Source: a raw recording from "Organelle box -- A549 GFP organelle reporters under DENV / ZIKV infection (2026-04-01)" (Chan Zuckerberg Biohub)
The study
Live A549 human lung adenocarcinoma cells, each well carrying one GFP-tagged organelle marker (SEC61B, TOMM20, EEA1 or CLTA), were imaged in 3D every 6 h on a spinning-disk confocal, either uninfected or infected with Dengue or Zika virus, two wells per condition.

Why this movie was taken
It is an uninfected control field (well C2), one of 16 uninfected fields with this marker (wells C1, C2), collected alongside 17 Dengue and 17 Zika fields. It was not chosen for what it shows and may be uneventful. Left panel: GFP-tagged EEA1, an early endosome marker, as the archive's maximum projection, which may not span the whole cell depth; reduced in size, gamma 0.7, fixed contrast, brightest parts can saturate. Right panel: label-free phase of the same field, one plane, reconstructed from brightfield. Scale 0.352 µm per pixel. Only 4 frames, at 0, 6, 12 and 18 h after the first; cells can move, divide or detach unseen between frames. Bleaching, drift and focus are uncorrected. Virtual-stain channels are not shown.

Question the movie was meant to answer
Without virus, what do the EEA1-labelled endosomes and the cells look like over 18 h, and what, if anything, changes, as a baseline for the infected wells?

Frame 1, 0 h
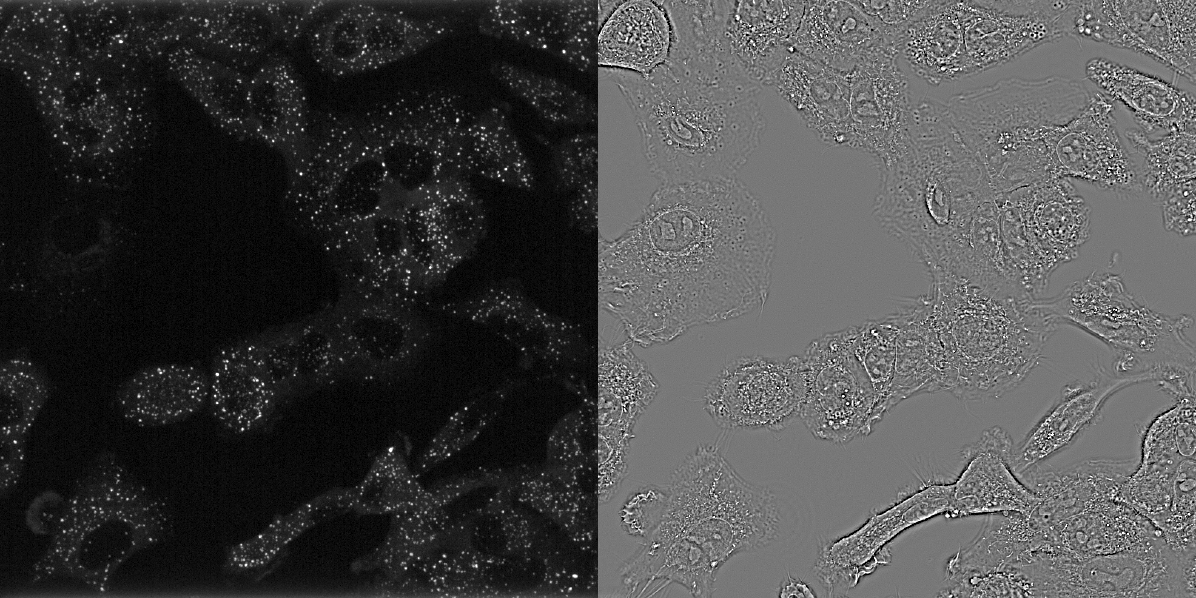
These A549 lung epithelial cells carry out continuous endocytosis, and GFP-EEA1 marks its first sorting station. EEA1 is a long coiled-coil tether that is known to bind Rab5-GTP and the lipid PI3P on early endosomes, capturing incoming vesicles for fusion. Cargo is then recycled or passed to late endosomes, while EEA1 cycles between membrane and cytosol. Dengue and Zika enter by endocytosis and need endosomal acidification to fuse, so these uninfected cells show how much the compartment varies without virus.

At the start the endosomal system looks dispersed and intact: most cells hold many separate EEA1 puncta throughout the cytoplasm, over a faint haze that is probably the unbound cytosolic pool, with nuclei excluded. Many puncta are near the resolution limit, so the brightest could be larger endosomes or unresolved clusters. Labelling differs between neighbours; the broad, flat cell beside the open area has a clear nucleus and spread lamella in phase but almost no puncta, probably reflecting low tagged-protein expression, although endosomes outside the projected depth could contribute.

The cells form loose islands with free substrate between them, ranging from flat and spread to spindle-shaped, so they have room to migrate and divide.

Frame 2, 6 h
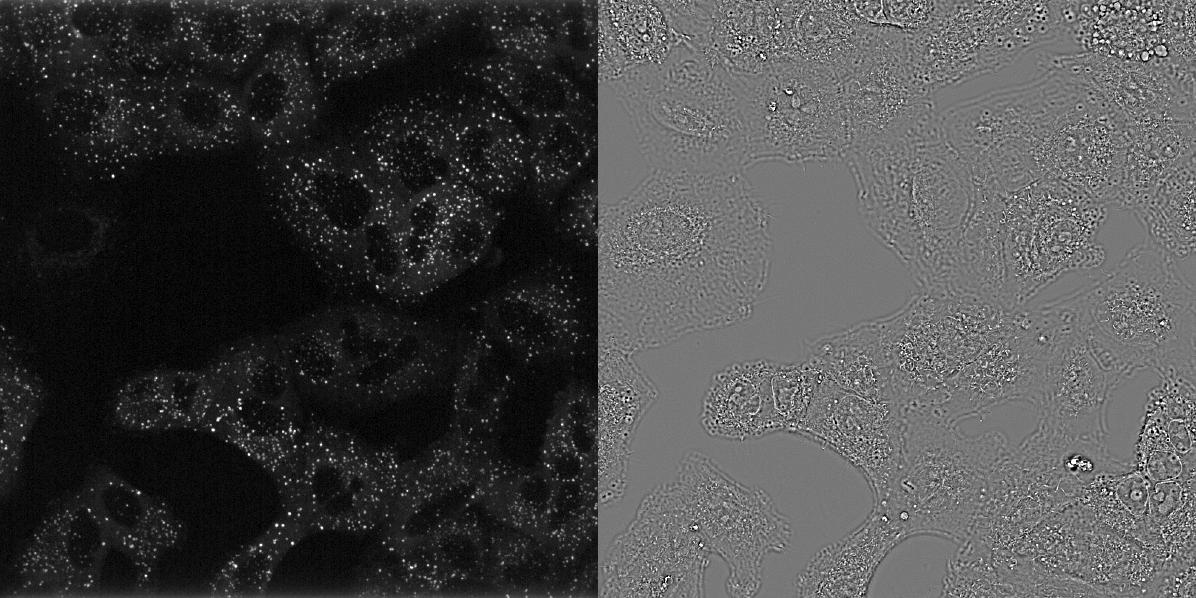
Over these 6 h the cells mainly reorganise by spreading and migrating, while their early endosomes stay punctate and scattered. Free substrate falls from about a quarter of the field to about 15%. Narrow and triangular cells below the central island give way to broader, flatter ones that bridge it to the lower group, and the upper cells also extend into open substrate. This probably reflects actin-driven protrusion and new adhesions, although arrival from outside the field could contribute. The bridge's smooth concave free edge suggests contractile tension between adhesion sites. In the lower-left group, where one labelled cell had a single nucleus, two nuclei now sit in separate lobes; a division during the gap, or respreading of the small rounded neighbour seen at 0 h, would explain this.

EEA1 puncta fill the cytoplasm of these spread cells at nearly the same density per covered area, without an obvious field-wide collapse around nuclei or swelling. That fits continuing turnover, but uptake itself is not measured. Positioning already differs between cells: in an upper-left cell many small puncta crowd one side of the nucleus. The flat, poorly labelled cell shows little beyond a diffuse haze around its nucleus, which still fits low expression.

In phase, a cell at the upper right margin is now ringed by many rounded bodies, where only a few were seen at 0 h. They look as dense as or denser than nucleoli, so lipid droplets, lamellar bodies or surface blebs fit better than fluid vacuoles; such changes can occur without virus.

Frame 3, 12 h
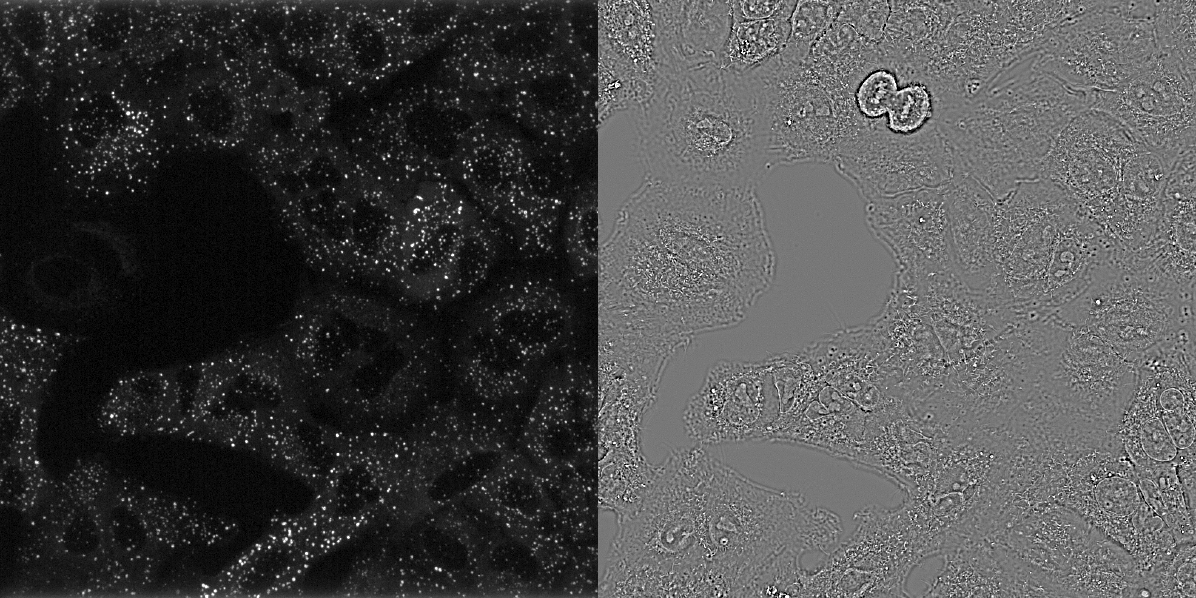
The epithelial cells are closing their gaps and dividing. The rounded pair in the upper island, new in phase, is joined at a deep furrow and holds one dense, chromosome-like band in each half, lying across the axis between them, so it is most likely a cell in late anaphase or telophase. Small EEA1 puncta lie over both halves, suggesting that each daughter inherits early endosomes, though cells beneath could add some in projection. In other human cells, RAB5 endosomes carrying EEA1 are found more in the mitotic cytoplasm than on the spindle (PMC6163544). Free substrate falls to about 9% of the field. Protruding edges have filled the notch beside the central island, and the left-hand arm of the lower group now reaches the cells below it, enclosing a smaller clearing. The flat, poorly labelled cell remains faint and its free edge has hardly advanced, so its neighbours are doing most of the closing.

Early endosomes stay dispersed in most cells, but bright ones become more common in some. In one central-island cell, where puncta were already crowded, EEA1 now marks a few elongated or curved clumps. The upper-left cell's one-sided group, faint at 6 h, is now much brighter, and the elongated cell bordering the lower clearing is packed with bright puncta. Rab5/EEA1-driven fusion, dynein transport toward the centrosome or more tagged protein could produce these patterns, as could unresolved crowding or a shift in focus.

The inclusion-filled cell at the upper right margin is no longer recognisable. Endosome clustering in single cells cannot by itself indicate infection.

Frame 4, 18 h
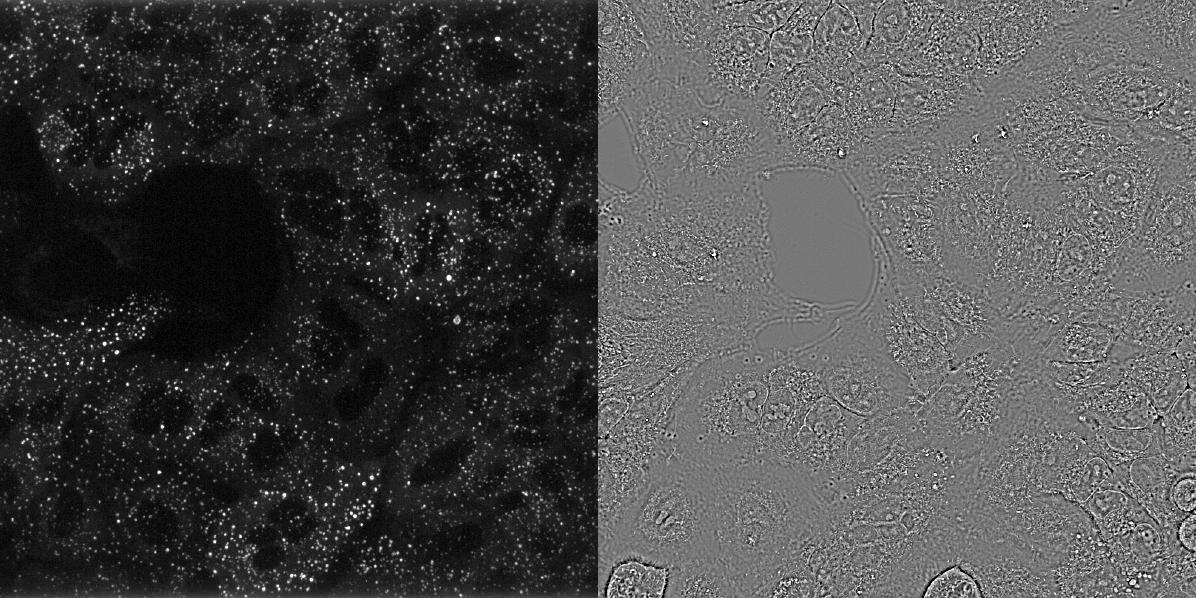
The epithelial cells have nearly completed a monolayer, leaving only about 3% of the field uncovered: the lower clearing is filled, and the central opening has shrunk to less than half its 12 h area, with smooth, taut-looking edges. A neighbour rich in EEA1 puncta has pushed along the lower side of the flat, poorly labelled cell and joins it to the lower group, with thin cell bridges cutting off a second, tiny gap; another remains at the left margin. The flat cell's own free edge has stayed almost in place, so the cells facing it have done most of the closing, probably by lamellipodial crawling with tension along concave edges. The furrowed pair is gone, and two adjacent cells with interphase nuclei lie at that site, as expected if the daughters respread. New rounded cells at the lower and right margins, including an adjacent pair, are probably mitotic, though detachment is possible.

Early endosomes remain separate puncta in most cells despite this crowding, and they lie denser per covered area than at 12 h, perhaps because crowded cells are thicker or carry more tagged protein. The central island's curved clumps are no longer seen, but bright puncta still crowd its nuclei. In the upper-left cell or cells, puncta now form two dense groups on opposite sides of the nuclear area; a division or a rearranged centrosomal cluster could explain this. The lower group's bright puncta persist from 12 h, probably in the same cell. One clear EEA1 ring about 2 µm across, right of the central island's lower edge, is probably an enlarged endosome. The baseline therefore combines cell-to-cell variation and growing confluence with no field-wide endosomal collapse.

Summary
A549 cells continually take up membrane and cargo. EEA1, recruited by Rab5 and PI3P in other work, tethers incoming vesicles at early endosomes before cargo is recycled or degraded. Here, GFP-EEA1 reports where that compartment lies, not how fast it works.

At 0 h, loose islands of spread and spindle-shaped cells held many scattered puncta, with large differences in labelling between neighbours. By 6 h, cells had spread and bridged the gaps, and puncta filled their broadened cytoplasm. At 12 h, a furrowed pair was most likely finishing mitosis, with EEA1 puncta over both halves, and a few cells held clumped, one-sided or unusually bright endosomes. By 18 h, the cells formed a nearly continuous sheet around one main opening. The dividing pair had given way to two adjacent spread cells, bright puncta persisted in a lower cell, and rounded cells at the margins were probably mitotic.

The sheet was therefore built by spreading and migration, with help from division, while the early endosomes remained mostly dispersed.

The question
The movie answers it partly. Without virus, EEA1 endosomes are numerous, mostly separate puncta outside the nuclei in all four frames, with no field-wide collapse or swelling. What changes clearly is the culture: uncovered substrate falls from about a quarter of the field to about 15, 9 and 3%. Detected puncta per covered area also rise by about 40% here, mainly after 6 h, and by about 10 to 23% in three other uninfected fields. Thicker crowded cells, loss of thin or poorly labelled area, or more tagged protein could cause this without more endosomes per cell. Single cells vary too, as the clumps at 12 h and one clear ring-like endosome at 18 h show. Infected wells should therefore be compared at matched times and confluence, using many cells. These fields, 6 h intervals and a limited projection cannot give endosome dynamics, uptake or endosome number per cell.

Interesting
1. Endosome patterns may persist in particular cells. The upper-left group is off-centre by 6 h, brighter at 12 h and two opposed groups at 18 h; the central island stays crowded after its curved clumps disappear. Dynein-driven gathering at centrosomes, division or expression level could explain this. Confidence is moderate for the patterns, low for the cause, because cell identity is uncertain. Minute-scale 3D tracking with a centrosome marker and dynein inhibition would test it.

2. The cell with rounded bodies at 6 h shows no obvious EEA1 rims around them, and in phase they look as dense as or denser than nucleoli. Lipid droplets, lamellar bodies or surface blebs are more likely than swollen early endosomes. Confidence is low, since the phase plane and projection may not match. Neutral-lipid dye, LAMP1, EEA1 and membrane imaging would distinguish them.

3. The broad, poorly labelled cell's free edge stayed within about 2 µm at mid-height for 18 h, while cells facing its lower part advanced by up to about 19 µm. It may be a slow or strongly adherent cell, while actomyosin tension smooths its neighbours' edges; other epithelia use purse-string contraction at concave edges and crawling at convex ones (PMC12527913). Confidence is good for the geometry, low for the mechanism. Live actin and myosin imaging, laser cutting and ROCK inhibition would test it.

